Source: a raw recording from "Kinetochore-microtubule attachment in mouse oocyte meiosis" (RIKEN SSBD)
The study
The authors ask how the stability of kinetochore-microtubule attachments is controlled in space and time during meiosis I in mouse oocytes, and what part Aurora B/C kinase activity plays.

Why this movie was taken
It is one of a set of oocyte recordings made for experiments with AZD1152, an Aurora B/C inhibitor. The archive says the drug was added 3 h after nuclear envelope breakdown, but the frame of addition is not recorded. The file name contains "AZD", but the set may include untreated controls, so treatment of this oocyte is not certain. It is one of two recordings in its session, probably consecutive parts. Left: confocal maximum projection of 17 planes 1.5 µm apart; green is mEGFP-CENP-C (kinetochores), magenta is H2B-mCherry (chromosomes). Right: transmitted light, middle plane only. 150 frames, about 5.14 min apart, 0 to 766.5 min; time zero is the start of recording, stage unknown. Field 30 µm, 0.119 µm per pixel. 32 frames are missing and black. Depth is lost in the projection; bleaching is uncorrected, contrast is fixed per channel, and whole-field jumps are probably microscope re-centring. Microtubules are not labelled.

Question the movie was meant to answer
How do the kinetochores and chromosomes of this oocyte move and arrange themselves over time, in an experiment testing Aurora B/C inhibition?

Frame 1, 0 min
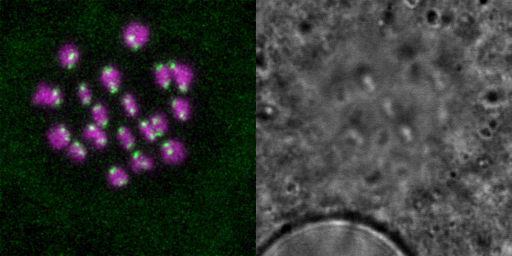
This is a mouse oocyte in meiosis I, with its homologous chromosomes paired as bivalents (normally 20) and held together by crossovers and arm cohesion. H2B-mCherry marks the chromatin, and mEGFP-CENP-C marks the kinetochores, where microtubules attach. In meiosis I the sister kinetochores of each homolog normally act as one unit, so a correctly attached bivalent is pulled toward both poles from its two ends. The mouse oocyte has no centrosomes; from other work, its spindle self-organizes over hours, and early attachments are often unstable and corrected. Aurora B/C kinases phosphorylate kinetochore proteins and weaken attachments. Inhibiting them with AZD1152 tests how this activity shapes chromosome movement, although treatment of this oocyte is uncertain.

The oocyte is probably in prometaphase I: about 19 bodies can be separated, condensed and scattered over roughly 19 µm, and transmitted light shows no nuclear boundary or nucleolus, only a granule-poor region that probably holds the forming spindle. Sister oocytes filmed through nuclear envelope breakdown look much like this 1.5 to 3 h after it. There is no plate. Several central bivalents are elongated along similar axes with CENP-C at opposite ends, suggesting that they have begun to orient on a spindle, though microtubules are unseen. Rounder peripheral bivalents, with CENP-C close together or to one side, may be less stretched or tilted in depth.

A smooth, granule-free sphere lies in the cytoplasm beside the spindle region. Sister oocytes hold similar spheres, in some even before breakdown, so it is probably an injection oil droplet or vacuole.

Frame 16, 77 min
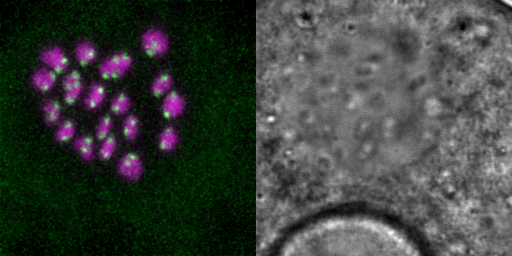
The chromosomes stay in a prometaphase-like state and turn together. The shared axis of the elongated central bivalents swings gradually through roughly 45°, and the outer bivalents circle in the same sense. This suggests they are coupled to one spindle-like structure that is rotating, although turning of the whole oocyte cannot be excluded.

Individual bivalents also shift within the group, briefly lining up end to end or overlapping in projection before separating. No plate forms: the group still spans about 18 µm, and no homologs have visibly separated. Most central bivalents keep CENP-C at opposite ends, consistent with continuing pull toward both poles, so orientation along an axis has not yet produced alignment at a common midplane.

Several rounder outer bivalents keep CENP-C facing the group's interior and chromatin facing outward. That persistence makes random tilt a weaker explanation than I first suggested. Their kinetochores probably engage a central microtubule mass while their arms lie at its surface. Nothing here can yet be assigned to Aurora B/C inhibition.

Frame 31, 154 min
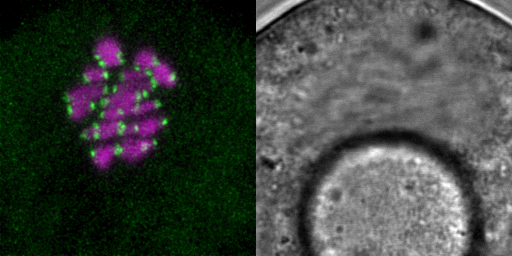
The bivalents are now under stronger, better-organized bipolar tension and are gathering toward the spindle's midzone. Most of the turning ended by about 103 min, when nearly all the central bivalents shared one axis. CENP-C then moved to the extreme tips of the chromatin, and homologous kinetochores in well-separated bivalents went from roughly 2.5 to over 3 µm apart, although tilt in depth affects this. The probable cause is firmer pull from opposite poles while crossovers hold the homologs together.

The group narrowed along the pull axis from about 18 to 13 µm, with marked crowding after 129 min. Bivalents still lie end to end in two or three files, so congression is incomplete. Several outer bivalents now hold CENP-C at two spread, inward-facing corners, supporting engagement with the spindle surface.

The granule-poor region has become elongated, with faint streaks parallel to the bivalents, consistent with a bipolar spindle. No homologs separate, and nothing here reveals Aurora B/C inhibition.

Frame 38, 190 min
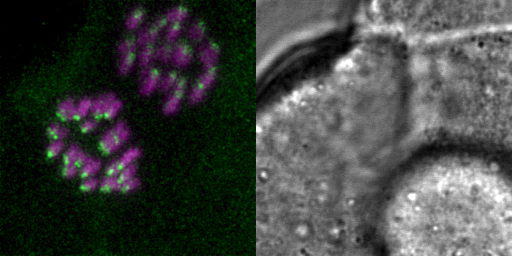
The oocyte has most likely entered anaphase I, with homologs released from each other and moved toward opposite poles. Through 180 min it still held intact bivalents, staggered rather than in a tight plate, while their common axis tilted and CENP-C stayed at opposite ends. At 190 min there are two groups of thinner chromatin rods, centred roughly 13 µm apart along that former axis. CENP-C mostly leads toward the pole in the group with the ring-like opening; this is less clear in the dimmer group. Probably separase cleaved arm cohesion, letting the existing pull separate the homologs, but the onset was not captured.

Transmitted light also shows a cortical notch and new boundaries running inward, possibly a cleavage furrow. So much change within about 10 min, across a missing frame, raises the possibility of an unrecorded time gap or refocusing.

Anaphase without a tight plate could fit Aurora B/C inhibition weakening the spindle checkpoint, but treatment remains unconfirmed and alignment may have occurred unseen.

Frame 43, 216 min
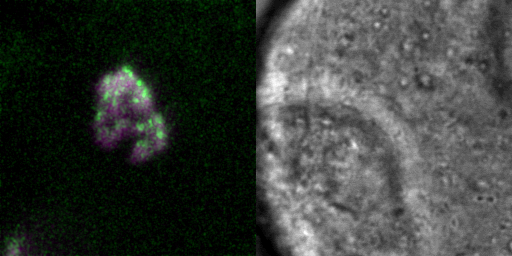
The oocyte is carrying its homolog sets farther apart and is probably completing meiosis I. Their centres separate from about 13 µm at 190 min to roughly 17 µm at 195 min and about 22 µm by 206 min, an estimate because one set is leaving the field. No chromatin lags in the visible gap. Such lengthening suggests spindle elongation, though microtubules are unseen.

Each visible set packs together: rods still separable at 195 min form a tight ring at 206 min and a blurred crescent at 216 min. In the crescent, CENP-C is brightest along the edge away from the other set, as expected when kinetochores lead. That partner now lies on the opposite side, so the view has probably switched to the other set; a large rotation is less likely.

Cell boundaries and a rounded cortical compartment suggest polar body formation, but cytokinesis is not clearly complete. From other work, Aurora B/C inhibition often disrupts it, so a completed polar body would argue against strong inhibition.

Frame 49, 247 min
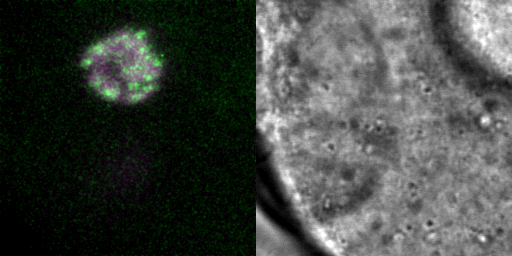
The homolog set now in view closes from a crescent into a compact, rounded rosette, probably at the end of meiosis I. Its two arms still gape at 221 and 226 min, but by 237 min the set is a disc about 9 µm across, which then holds its form to 247 min. CENP-C foci ring its rim, with others inside. Either the chromosomes are packing around a spindle pole, or the set has turned so that we look along the spindle axis; probably both contribute.

Its partner leaves view after 216 min. At 247 min a faint, diffuse H2B patch about 12 µm away may be that partner, lying near the edge of the imaged depth. This would fit a tilted axis, so rotation of the axis out of the image plane is likely to contribute.

The chromatin stays textured and CENP-C punctate, giving no sign of a re-formed nucleus, as expected if the oocyte is heading for meiosis II. Shifting cortical boundaries overlap both sets, so which set would stay in the oocyte, whether a polar body is complete, and any drug effect remain unresolved.

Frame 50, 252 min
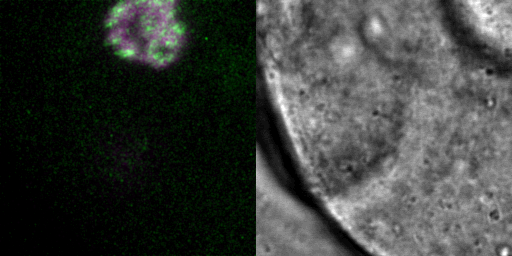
The homolog set in view stays condensed but is rearranging inside, with no sign yet of a new spindle or a re-formed nucleus. Its round outline has become lobed: CENP-C foci form a small ring in one protruding lobe, and a chromatin-poor gap lies beside the centre. The individual chromosomes are probably shifting against one another as anaphase microtubules reorganize, although tilting of the set could look the same.

The set moves about 5 µm toward the field edge, which now cuts it off, but the cytoplasm around it moves about 3.5 µm in a similar direction. This is therefore mostly whole-cell or stage movement, not poleward transport. The faint H2B patch is too diffuse to show whether the separation changed.

The granule-poor zone still meets the cortex with a fairly sharp edge, but no new furrow closes, so polar body completion remains unresolved.

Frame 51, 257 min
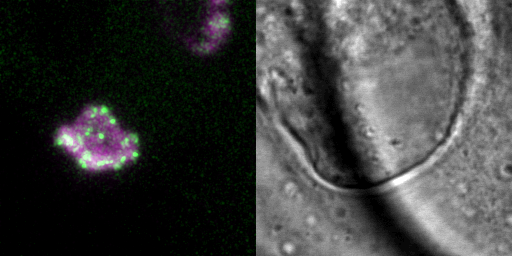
The oocyte appears to be in a late stage of meiosis I, with two condensed homolog sets well apart and one apparently in a rounded cortical compartment, probably a forming polar body. The abrupt change of view suggests refocusing or re-centring, so this interval cannot be read as chromosome movement. The sharp set lies close to where the faint H2B patch was, and a crescent at the field edge may be the former bright set. The sharp set also stands to its partner in the same direction as the bright ring-like set did at 206 min, again over a rounded compartment, so it is probably that set; the identity is likely but unproven.

The sets' centres are at least about 19 µm apart in projection, with no chromatin bridges or lagging chromosomes between them. CENP-C marks discrete foci around the sharp set's rim, with a few inside, and neither set shows a re-formed nucleus.

The compartment has a smooth, continuous edge where visible and is over 20 µm wide, large for a polar body. Its neck lies outside the view, so completed cytokinesis and drug effect remain unresolved.

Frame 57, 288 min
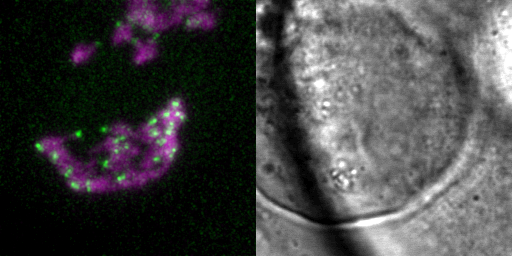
Both homolog sets are loosening while their chromosomes stay condensed, which suggests that the oocyte has bypassed interphase and is beginning to reorganize for meiosis II. The sharper set keeps its compact, roughly 10 µm form until about 262 min, elongates, then opens quickly after 273 min into a curved array about 17 to 18 µm across. CENP-C foci spread through it. Two foci, about 3 µm apart, lie in the gap between an outer lobe and a central cluster, just off the bulk chromatin. Either microtubules have drawn these kinetochores out, or the opening set is stretching the chromatin between its parts; turning of a disc into side view could also contribute to the opening.

The other set passes from a ring at 262 min to separate rods by 268 min, then scatters, with one chromosome apart from the rest at 288 min. Turning alone would not explain this. No nucleus re-forms.

The rounded compartment now spans about 25 µm, oversized for a polar body, and its outline overlaps the curved set and at least part of the other. The sets are therefore not clearly in separate cells. Loosening of both together could reflect shared cytoplasm after failed cytokinesis, as Aurora B/C inhibition might cause, but neither failure nor treatment is established.

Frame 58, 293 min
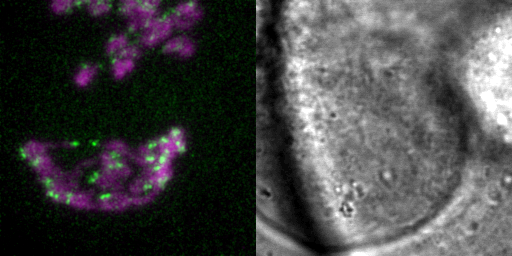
Both chromosome sets continue to loosen while staying condensed, further supporting reorganization toward meiosis II, although no organized spindle can be inferred. The curved set spreads by about 2 µm, to 19 or 20 µm, flattens slightly and turns a little. Most of its apparent travel is shared with the other set and the cytoplasmic granules, so it is whole-cell or stage movement rather than transport by a spindle.

Two CENP-C foci remain just off the bulk of the curved set for a second frame, but they have moved closer, from about 3 to 2.3 µm apart. A faint H2B strand now runs from the outer lobe to the nearer focus, and the other focus lies beside the central cluster. They may be linked kinetochores at the middle of chromatin stretched between the two parts, although projection could exaggerate this.

In the other set, the shared shift brings more chromosomes into view. They lie as separate bodies in no common plane across at least 17 µm, many with CENP-C nearby, so dispersal involves most visible chromosomes, not one stray.

Neither set shows a nucleus. The compartment's altered edges accompany a focus change, so cytokinesis and drug effect remain unresolved.

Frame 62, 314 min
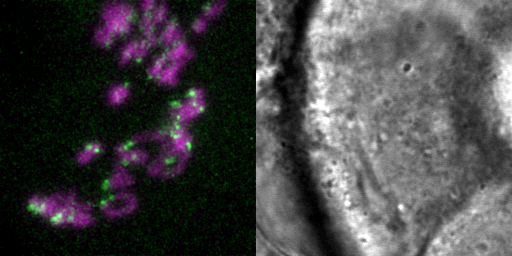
Both chromosome sets are scattering further, and stretched chromatin inside the curved set is coming free. The clearest case is the pair of CENP-C foci that sat off the bulk. At 298 min they are about 2 µm apart, with an H2B strand running from one of them back to the outer lobe and the central cluster beside the other. By 304 min the strand has come away from the outer lobe and the foci are under 1 µm apart, with chromatin on both sides of them. By 309 min this is one short rod, and by 314 min a compact rod with both foci at one end. The foci are probably sister kinetochores still joined at the centromere, whose arms were stretched between two parts of the opening set and recoiled on release. Kinetochores drawn out by microtubules remain possible, but they would not readily explain foci lying between two arms of chromatin and converging.

The curved set also breaks into groups, its outer lobe splitting away after 298 min, and its span grows from about 19 to 24 µm. Its opposite tip advances toward the other set, which approaches it, narrowing the gap from roughly 7 to 2 µm in projection; microtubules probably move these groups.

No clear membrane separates the sets, fitting shared cytoplasm, but a shifting edge overlaps the other set and fine lines appear inside the compartment. Failed cytokinesis and drug effect therefore remain unproven.

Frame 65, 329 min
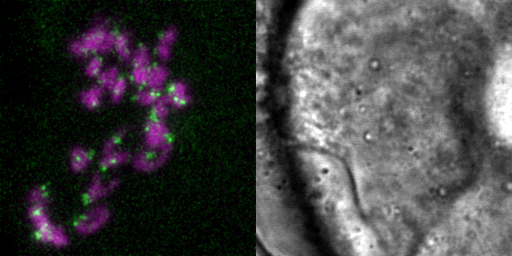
The two homolog sets now overlap in projection, with microtubules probably moving chromosomes through the cytoplasm. The roughly 2 µm gap closes in projection by 324 min, and the curved set's near tip, with its bright CENP-C foci, then lies over the other set's rods. The tip's advance exceeds the shared drift, so this is partly real movement, but the sets may lie at different depths and contact is not shown. The other set loosens into separate rods, many with CENP-C on one side or end. No common axis or plate forms, and no nucleus returns.

In the curved set, the outer lobe swings by very roughly 50° and narrows, while the freed rod becomes rounder, probably because it is turning.

No membrane is visible where the sets overlap, favouring shared cytoplasm. However, a sharp boundary from 319 min encloses a narrow compartment beside the cell edge, overlapping the outer lobe. Some chromosomes may therefore lie in a fragment or beneath a membrane fold; cytokinesis failure and drug effect remain unproven.

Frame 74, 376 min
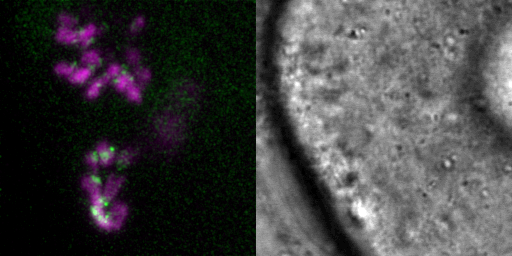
The chromosomes stay condensed and reorganize locally, without forming a shared metaphase plate. The arrangement mostly holds until 355 min. By 360 min the curved set's outer lobe and nearby rods lie close together, their width reduced from about 9 to 5 µm, with CENP-C concentrated along one side. Microtubules are probably gathering these kinetochores, but CENP-C brightens and the other set sharpens in the same 5 min, so a change of focus or turning exaggerates the step.

The other set resolves into short paired rods, several with CENP-C near their junction. They are probably sister chromatids whose arms have opened while centromeres remain joined, as expected after meiosis I.

A gap separates the sets again at 360 min; by 370 min the curved set's near tip is a faint H2B blur while its neighbours stay sharp, so it probably lies at another depth.

The boundaries between the compartment and the rest of the oocyte are fading. By 355 min the narrow compartment is gone and only a thin, straight line remains; by 360 min that too has vanished, leaving continuous granular cytoplasm inside a cell edge that has not moved. This favours furrow regression over completed division. In mouse oocytes lacking Aurora B and C activity, polar bodies start to form, fail to complete cytokinesis and are retracted (PMC3937256). Refocusing could still hide a membrane, and treatment is unconfirmed.

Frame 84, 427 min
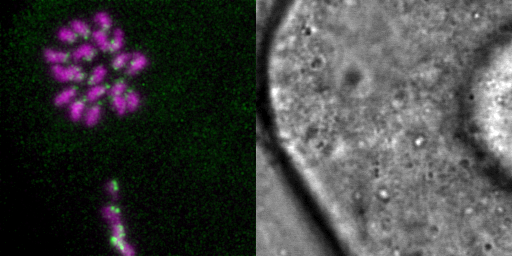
One chromosome set has gathered into a meiosis II-like array, with kinetochores probably engaged by microtubules at its centre. About 18 to 20 condensed bodies fill a disc roughly 13 µm across, close to one complete set of 20 sister pairs. By 427 min they are more evenly spaced than at 417 min, and the rim bodies mostly point CENP-C inward and arms outward. This could be a metaphase II plate seen along its spindle axis or chromosomes around a single pole; the projection cannot distinguish them. A focal jump after 412 min brings most of the set into view, so its assembly time is unknown.

The curved set's visible lobe becomes a narrow file with paired CENP-C foci, probably sister kinetochores, although turning or depth loss could contribute. Its blurred tip briefly sharpens into bodies with CENP-C at 386 min, supporting separation in depth.

The granular cytoplasm shows no membrane between the sets, still favouring failed cytokinesis, but neither failure nor drug effect is proven.

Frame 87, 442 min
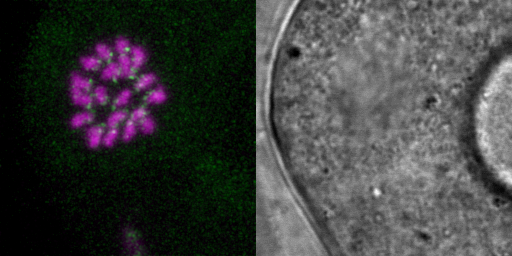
The gathered chromosome set holds its meiosis II-like arrangement while its members adjust locally, as expected if kinetochores stay engaged with a common microtubule array. The set remains about 12 to 13 µm across and becomes slightly rounder. Lower rim bodies that were clustered at 427 min sit more nearly side by side by 442 min, with CENP-C toward the interior and arms outward. Chromatin-poor gaps persist inside, and a granule-poor zone overlies the set, fitting a spindle around it, though one pole and two poles remain indistinguishable. The number of bodies does not clearly change, so there is no sign that sister chromatids have separated; from other work, mouse eggs normally arrest at metaphase II.

The narrow file from the other set moves toward the field edge and fades to a blurred tip. Its gap from the gathered set appears to grow from about 6 to 9 µm, but a simultaneous focus change makes real separation uncertain. No membrane appears between the sets; failed cytokinesis and drug effect remain unproven.

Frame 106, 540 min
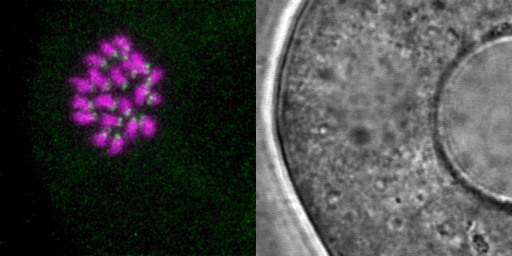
The gathered set stays condensed for another 98 min without anaphase or a re-formed nucleus, consistent with a meiosis II-like arrest. It remains about 11 by 13-14 µm, with roughly 20 bodies, so sister chromatids have not visibly separated.

Inside, the chromosomes shift and crowd until about 509 min, then become more separate and more uniformly oriented. By 525-540 min most bodies on the side near the cortex point their arms toward it and their CENP-C toward the cell interior, while foci concentrate in the interior-facing half. Microtubules are probably drawing kinetochores toward one off-centre focus. This favours a single pole over a plate seen end-on, though a tilted bipolar spindle could look similar.

The other set is out of view from 473 min, so its fate is unknown. The smooth, granule-free sphere nearby, about 20 µm wide, is the kind of inclusion this oocyte has held since before anaphase, not the rounded compartment that overlay the chromosome sets; it is probably an oil droplet or vacuole. The cell edge in view is smooth, with no polar body beside the set, but failed cytokinesis and drug effect remain unproven.

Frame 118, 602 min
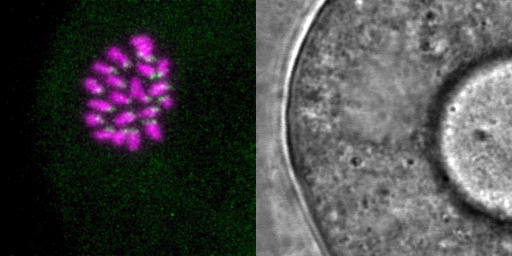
The gathered chromosome set settles into a more regular, fan-like array, probably because its kinetochores are drawn toward one focus near its interior-facing side. The cortex-side bodies are already ordered at 550-561 min. By 602 min, most bodies slant toward that side, with CENP-C at the leading end and arms trailing toward the cortex. Bodies on the far side point their CENP-C back toward the same region, so the pattern is convergent rather than a shared drift.

Most bodies carry CENP-C, sometimes as two foci, at one end only. Mouse chromosomes are telocentric, so joined sisters carry both kinetochores at one end whether they face one pole or two. One-ended CENP-C therefore does not identify the spindle. Off-centre convergence favours a single pole, but a bipolar metaphase II spindle tilted in depth could give the same picture. Even a monopolar spindle would not by itself show Aurora B/C inhibition.

A granule-poor, faintly streaked zone overlies the set, consistent with microtubules. The set remains about 10.5 by 14 µm with roughly 20 bodies, so there is no anaphase or nucleus. The smooth sphere's darker rim probably reflects refocusing.

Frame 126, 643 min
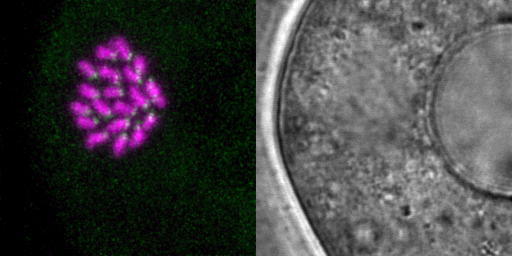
The chromosome set holds its convergent arrangement, with kinetochores probably still held near one focus by a persistent microtubule array. By 617 min, the crowded bodies on the lower rim have spread apart into a radial fan, CENP-C inward and arms outward. The upper clump resolves into two rods; one projects its arm outward at 622 min and lies closer in by 643 min. Bodies near the interior-facing edge also reorient, their CENP-C still turned mostly toward a common region there. Neighbours thus adjust individually while the overall pattern persists.

About 20 condensed bodies remain within roughly 11 by 14 µm, without anaphase or a nucleus. The set's small shift toward the cortical side is largely shared with the cell edge and sphere, so it is not clear spindle transport.

Off-centre convergence still favours one pole, but a tilted bipolar spindle remains possible, and drug effect stays unproven.

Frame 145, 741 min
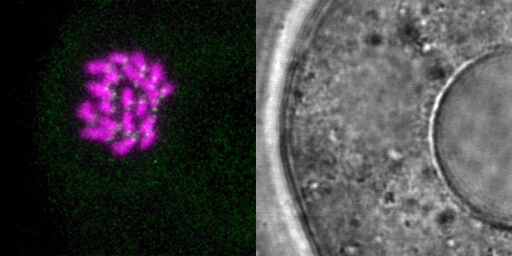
The kinetochores remain turned toward the interior of the gathered set, probably held by a persistent microtubule array, though individual chromosomes change direction within it. At 674 min most bodies lie in near-parallel rows, with arms toward the cortex and CENP-C toward the cell interior. By 710-725 min several central bodies have turned steeply across that direction, while most rim bodies still point CENP-C inward.

The set then compacts: its length along the cortex falls from about 13.5 to 12 µm between 725 and 741 min. Cortex-side bodies overlap, and central ones line up almost end to end beside a chromatin-poor gap. This probably combines shifting attachments with tilting of the whole array, which would bring bodies at different depths over one another. One pole still fits, but a tilted bipolar spindle is not excluded.

Roughly 20 condensed bodies remain, with no separating sets or nucleus, consistent with continued meiosis II-like arrest. Drug effect remains unproven.

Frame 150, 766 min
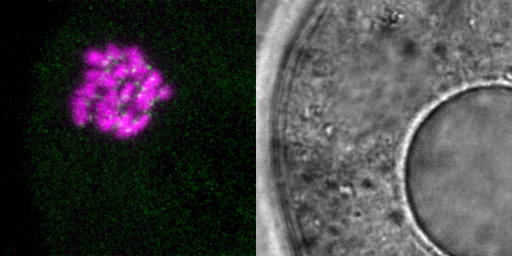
The gathered set stays condensed to the end of the recording, without anaphase or a re-formed nucleus, but its kinetochore pattern becomes less convergent. Most bodies hold their places until 751 min. By 761 min the central end-to-end pair has broken up, one member joining the crowded lower rim. By 766 min that rim overlaps into a curved mass, a cortex-side body lies along the cortex, and CENP-C foci are spread among the bodies and around small chromatin-poor gaps. The length along the cortex fluctuates, then falls to between 11 and 12 µm in the last 5 min. Individual attachments probably keep shifting while the array tilts, so one off-centre pole looks less certain than I suggested.

The smooth sphere slides about 6 µm past the set, mostly along the cortex, while the cell edge moves much less. It behaves as a movable inclusion, and a sphere of similar size has been in this oocyte since before anaphase, so it is an oil droplet or vacuole rather than a polar body.

The oocyte therefore separated its homologs, but failed cytokinesis, spindle form and any AZD1152 effect remain unproven.

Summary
In meiosis I, kinetochores pull each bivalent toward both poles while crossovers and arm cohesion resist. At 0 min the bivalents were scattered, as in sister oocytes 1.5-3 h after nuclear envelope breakdown; they turned together until about 103 min, then stretched, with CENP-C at opposite tips, and gathered by 154 min without a visible tight plate. Between 180 and 190 min, across a missing frame, the homologs separated, and the sets moved to about 22 µm apart by 206 min. A furrow-like notch and a rounded, polar-body-like compartment appeared. One set packed into a rosette at 247 min. Both stayed condensed with no re-formed nucleus, then loosened and scattered (about 262-314 min). The compartment's boundaries faded and were gone by 360 min, probably because the furrow regressed. By 427 min one set of roughly 20 bodies formed a compact array with CENP-C mostly inward and arms outward. Its members kept shifting, and the array compacted by 766 min without anaphase; the other set left view by 473 min. The smooth sphere, present from 0 min, is probably an oil droplet or vacuole, not a polar body.

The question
The movie answers this partly. It shows the arrangement well: scattered bivalents (0 min), bipolar stretching and partial congression (103-180 min), homolog separation (190-206 min), dispersal (262-314 min) and a compact meiosis II-like array (427-766 min). Stretching before anaphase shows that many kinetochores could be pulled from opposite sides.

It does not answer what Aurora B/C inhibition does. Treatment and time of addition are unknown, the sister recordings end in prometaphase I and cannot serve as controls for anaphase or later, and microtubules are unlabelled, so attachment stability is only inferred. Anaphase without a visible plate fits inhibition. So does a polar-body-like compartment that disappears, since mouse oocytes lacking Aurora B and C activity start to extrude polar bodies and then retract them (PMC3937256). Focus changes and missing frames leave both unproven here.

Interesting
1. Both homolog sets scatter after anaphase (262-314 min). In one, two CENP-C foci about 3 µm apart converge to about 1 µm as a chromatin strand comes free and shortens. This looks like a sister pair, still joined at its centromere, recoiling after its arms were stretched by the opening set; microtubule pulling on kinetochores is the alternative. I am fairly sure of the dispersal and the convergence, less of the cause. Labelling microtubules, or briefly depolymerizing them, would test this.

2. In the late array, many rim bodies keep CENP-C inward and arms outward (clear at 442 min, weaker by 766 min). This could mean one pole, or a bipolar spindle seen end-on or tilted; telocentric chromosomes carry both sister kinetochores at one end in either case. My confidence in one pole is low. Tubulin and pole-marker imaging, with three-dimensional kinetochore tracking, would decide.

3. CENP-C foci look dimmer in the late array than earlier, but this is probably not loss from kinetochores. Between 442 and 766 min the foci hold nearly the same brightness while H2B-mCherry rises by roughly 60%, and between 267 and 427 min the two sets differ in CENP-C by about 1.4- to 2.4-fold within the same frame. Depth, and which set is in view, therefore explain much of the drop. Confidence is moderate. Imaging both sets at matched depth, or antibody staining of endogenous CENP-C, would test it.

